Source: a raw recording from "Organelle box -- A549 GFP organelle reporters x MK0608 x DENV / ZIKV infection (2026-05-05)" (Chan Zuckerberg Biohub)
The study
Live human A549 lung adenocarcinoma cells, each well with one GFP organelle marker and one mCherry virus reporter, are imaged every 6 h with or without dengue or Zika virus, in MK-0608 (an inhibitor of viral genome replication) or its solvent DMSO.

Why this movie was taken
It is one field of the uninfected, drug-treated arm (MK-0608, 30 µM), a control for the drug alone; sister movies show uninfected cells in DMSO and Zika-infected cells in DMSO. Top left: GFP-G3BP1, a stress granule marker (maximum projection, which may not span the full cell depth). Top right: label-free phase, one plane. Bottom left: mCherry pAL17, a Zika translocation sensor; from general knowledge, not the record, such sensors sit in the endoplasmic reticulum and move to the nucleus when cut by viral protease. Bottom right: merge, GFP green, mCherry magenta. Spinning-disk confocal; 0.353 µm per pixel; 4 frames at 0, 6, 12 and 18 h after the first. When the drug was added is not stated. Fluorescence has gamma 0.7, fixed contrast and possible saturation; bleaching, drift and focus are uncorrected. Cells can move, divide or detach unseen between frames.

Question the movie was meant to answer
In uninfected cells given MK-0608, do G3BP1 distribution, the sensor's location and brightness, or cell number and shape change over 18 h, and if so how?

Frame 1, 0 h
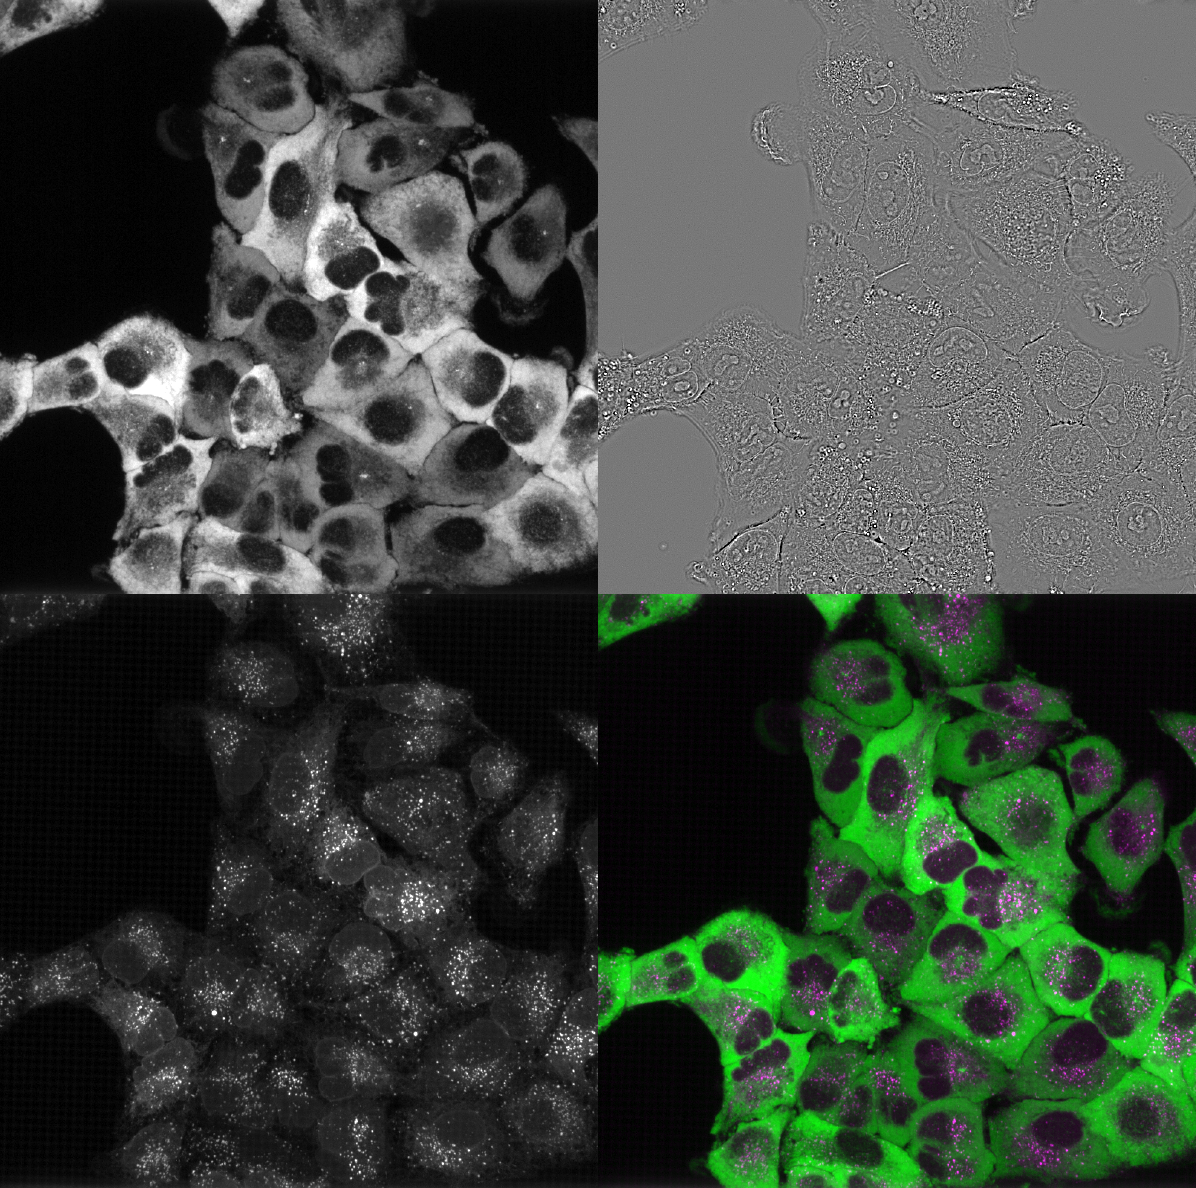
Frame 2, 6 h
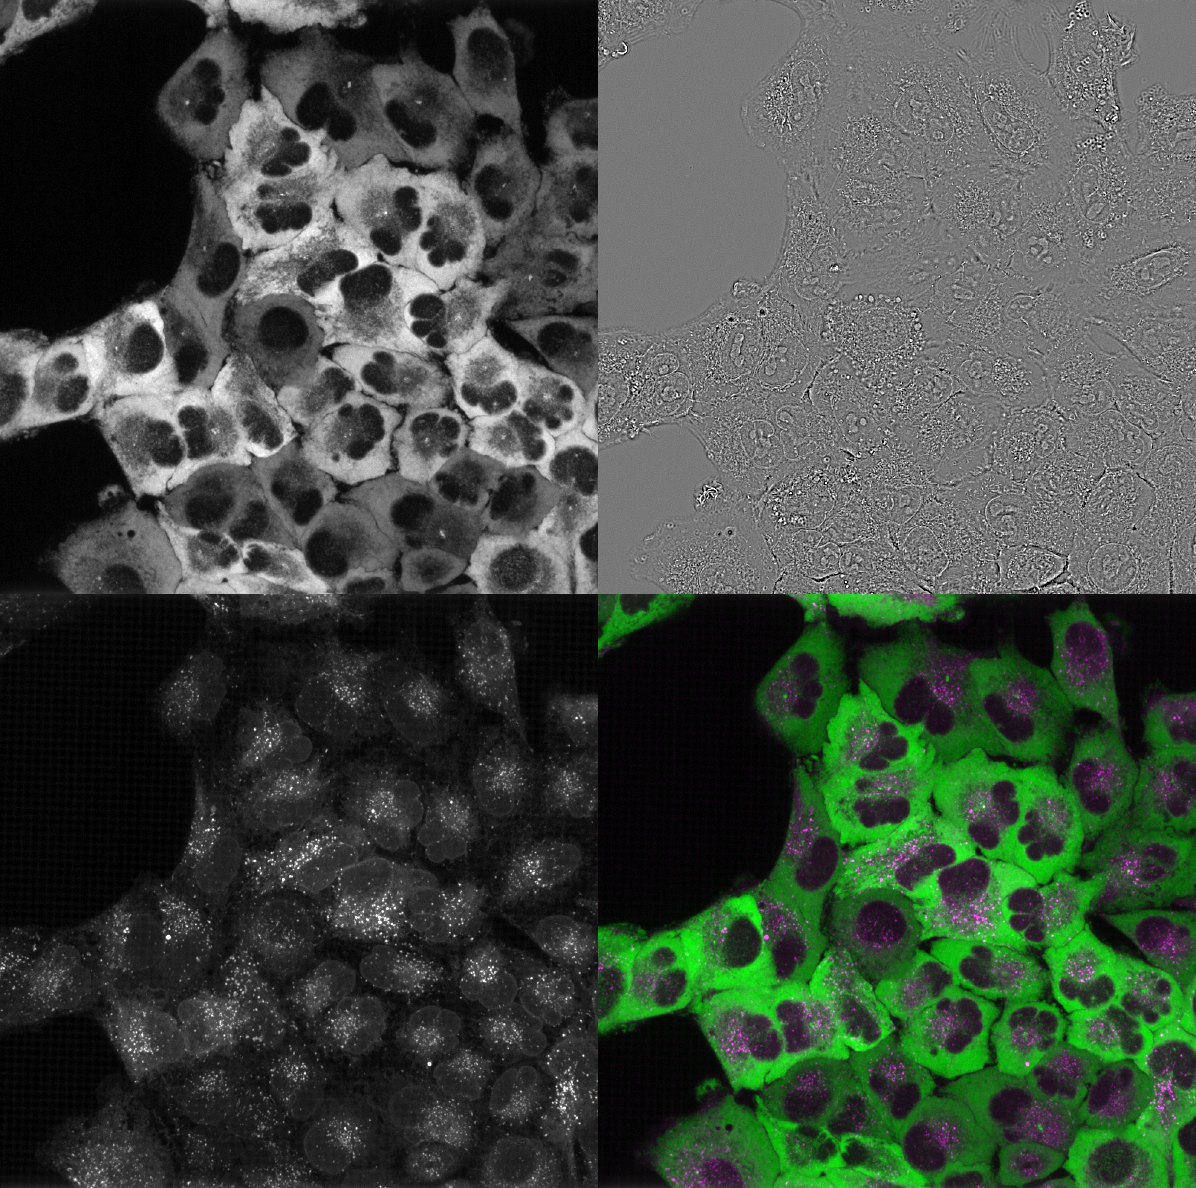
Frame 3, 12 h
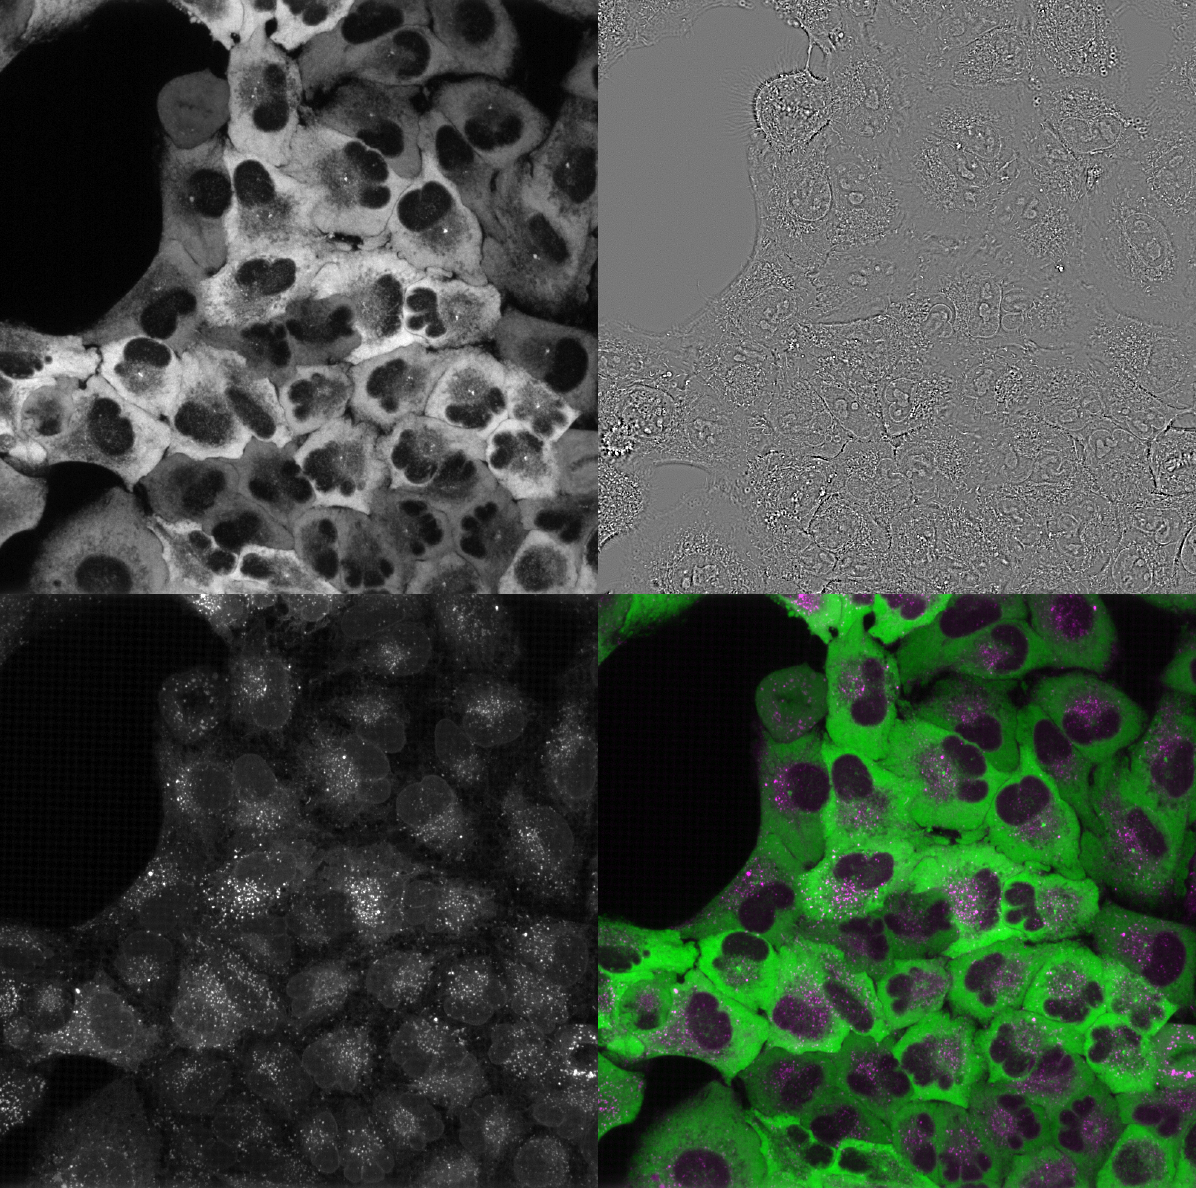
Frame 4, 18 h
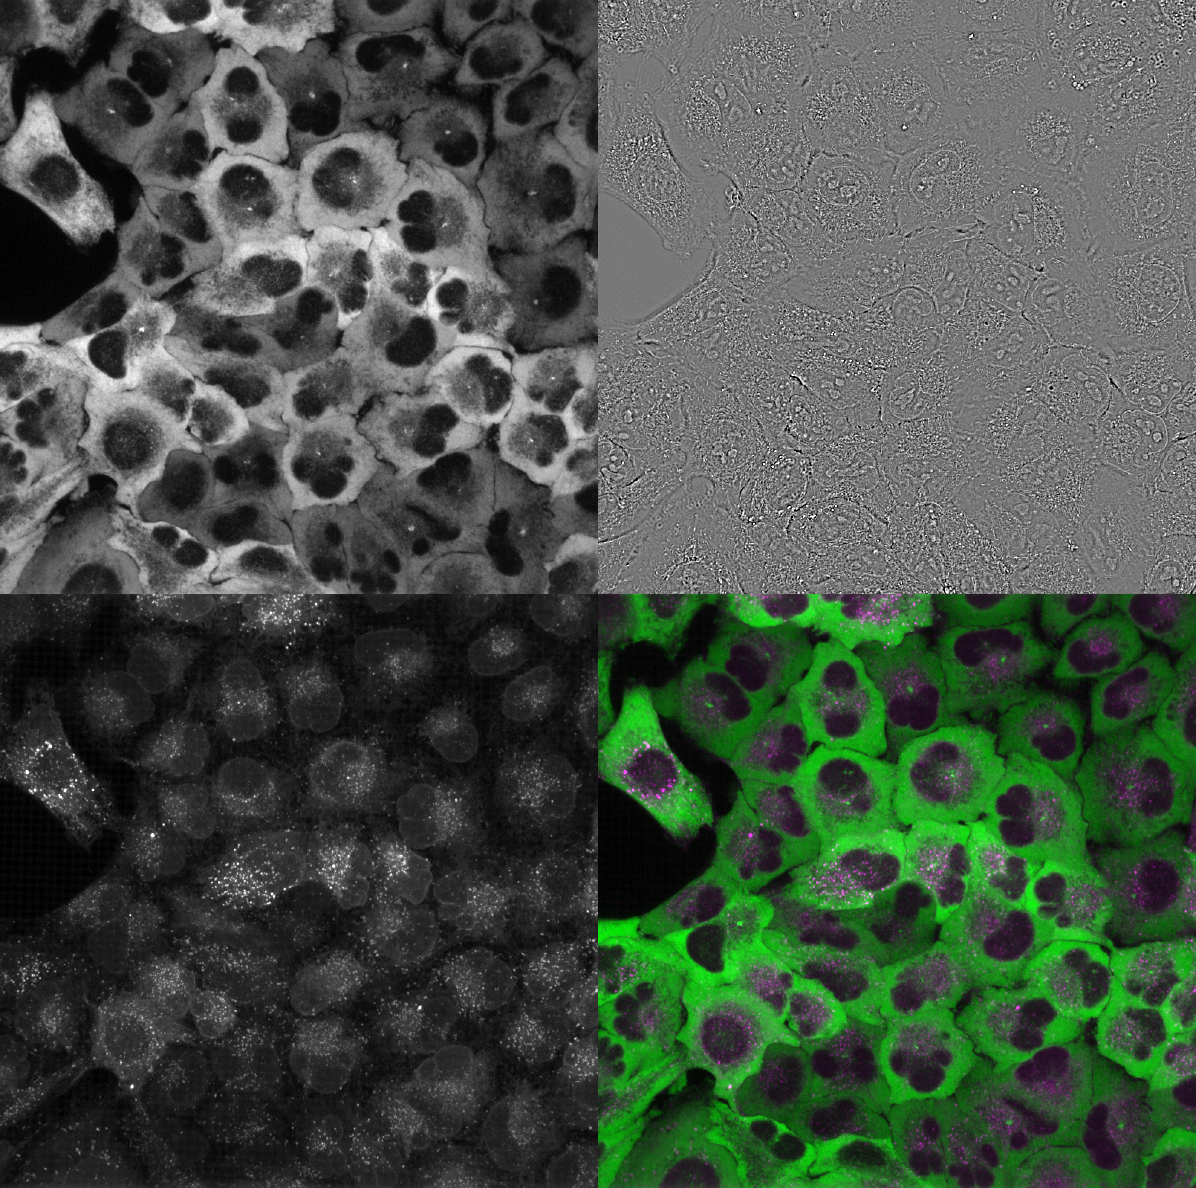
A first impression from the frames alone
In probable daughter pairs, lobed nuclei lie close together with their concavities facing outward. In several pairs matched in G3BP1 brightness, the two lobed nuclei sit near the shared border and the grainy pockets, some holding a G3BP1 speck, lie on the far sides. Anaphase spindle poles also lie on the far sides, so the reforming nucleus may keep an imprint of the pole or centrosome. This is a more specific idea than generic lobing from crowding or aneuploidy, and a fixed geometry would point to it. Pair identity is inferred from matching brightness, and I judged orientation by eye in only a few pairs.

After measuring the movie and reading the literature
Some sister nuclei sit back to back
In some likely sister cells the grainy pocket beside the nucleus lies on the side away from the sister, but across six fields the nuclear notches showed no such preference, so a lasting imprint of division is not supported.

The test that matters most came out against the finding. In six uninfected fields, 39 of 125 nuclear concavities in brightness-matched neighbours pointed within 45 degrees of outward, against 38 of 131 in unmatched neighbours. Matching brightness therefore did not predict outward notches. The tests that could show an imprint (minute-scale tracking, centrosome and chromatin markers, microtubule perturbation) cannot be run on four frames six hours apart.

What can be seen is narrower. The main movie has several convincing back-to-back pairs, and there concavities were outward in matched pairs (0.38 vs -0.05, p=0.02). This weakened with stricter pairing (p=0.38) and failed in five of five other fields. Some measurements ran the other way: in DMSO nearest neighbours, unmatched concavities were more outward (p=0.037).

The grainy pocket behaves a little differently. Specks lay within 45 degrees of outward in 26 of 77 cases in matched pairs and 27 of 115 in unmatched; both were outward in 8 of 15 versus 5 of 27 pairs. Corrected mCherry puncta agreed weakly: 111 of 368 versus 86 of 370. This is a small tendency. Pairs recur across frames, a held-out field gave the same sign without significance, G_2_10 showed none, and stricter outlines reduced mCherry to p=0.19.

In four pairs following apparent mitoses, five of eight pockets were outward, three sideways and none inward, but I marked them by hand, unblinded. Automatic outlines put only two of six concavities within 45 degrees. One daughter later turned to 165 degrees. The clearest such pair is in DMSO.

Image handling could contribute. A GFP maximum projection can merge heights, hide shallow notches under cytoplasm, or place a speck above the nucleus beside it; fixed contrast and gamma affect outlines and can saturate bright cells. These would blur orientation rather than obviously turn it outward only in matched pairs, but segmentation errors limit the negative result. Some cells also show little mCherry, adding noise. Six-hour gaps make most sister links inferential.

I infer ordinary post-mitotic geometry, with the cell centre starting distal and then wandering, plus packing. The nearest paper I opened, PMC7072206, shows interphase nuclei shaped around the pole aster when TPX2 is in excess. What remains new here is only a weak pocket-angle tendency in unperturbed A549 sister-like pairs in these fields. No wider claim is justified.

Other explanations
Packing alone (about 20%): close nuclei leave room only on far sides. For: uncorrected mCherry is outward even in unmatched neighbours, 0.27. Against: specks differ at similar spacing (52-54 px).

Selection by eye or chance in one field (about 12%; most likely source of the concavity claim): main-movie concavity p=0.02 becomes 0.38 under stricter pairing and fails in 5/5 other movies. Against: speck difference holds pooled.

Lasting mitotic imprint (about 3%): for, outward shapes in the G_2_2 pair (concavity 51 and 39 deg); against, 39/125 vs 38/131 concavities, and reversal of one daughter by 18 h.

Drug effect: not indicated; pairs also occur in DMSO, though the arms were not formally compared.

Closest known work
Nearest opened: PMC7072206 (passages read). Excess TPX2 in RPE-1 gives doughnut nuclei from telophase into interphase, often with the centrosome inside. Same: interphase nuclear shape arising around the pole aster. Differs: overexpression, holes; no sister-axis angle in the passages read.

PMC12669695 (passages read): new HeLa nuclei bend around NuMA-rich poles under Aurora A inhibition. Differs: perturbed cells, up to about 1 h or more, no later sister geometry in passages read.

PMC4350100 (passages read): YB-1 knockdown gives lobulated nuclei through misplaced microtubules; no orientation in passages read.

PMC11647624 (passages read): vimentin gathers at concavities in MDA-MB-231, and its loss limits TGF-beta-induced dysmorphia in A549. Not linked to sisters.

PMC7290758 (passages read): compact Golgi in RPE1 daughters. No concavity in passages read.

PMC8933627 (abstract in search only): oldest centrosome moves to the bridge before abscission.

Left as new: only a weak pocket-angle tendency in unperturbed A549 sister-like pairs.

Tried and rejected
Results against my reading: with mutual nearest neighbours, DMSO concavity was more outward in unmatched pairs (0.47 vs 0.03, p=0.037), and pooled it was 0.26 vs 0.09 (p=0.21); DMSO specks showed no difference (0.15 vs 0.09, p=0.97); main-movie specks 0.08 vs -0.18 (p=0.35). Pairs of intermediate brightness had concavities as outward as matched ones (0.14 vs 0.16). In G_2_10 neither pocket marker was biased. The held-out G_2_13 was non-significant, and only 6/24 matched concavities were outward vs 7/17 unmatched.

Rejected: first segmentation, uncorrected mCherry as main test, drug dependence. A check failed after its positive control and was rerun as a check. Mitoses with daughters that could not be identified were not used: G_3_7, right edge of G_3_0, G_2_10, G_2_13.

Needed but impossible here: minutes-scale lineage tracking, centrosome and chromatin markers, microtubule or dynein perturbation.

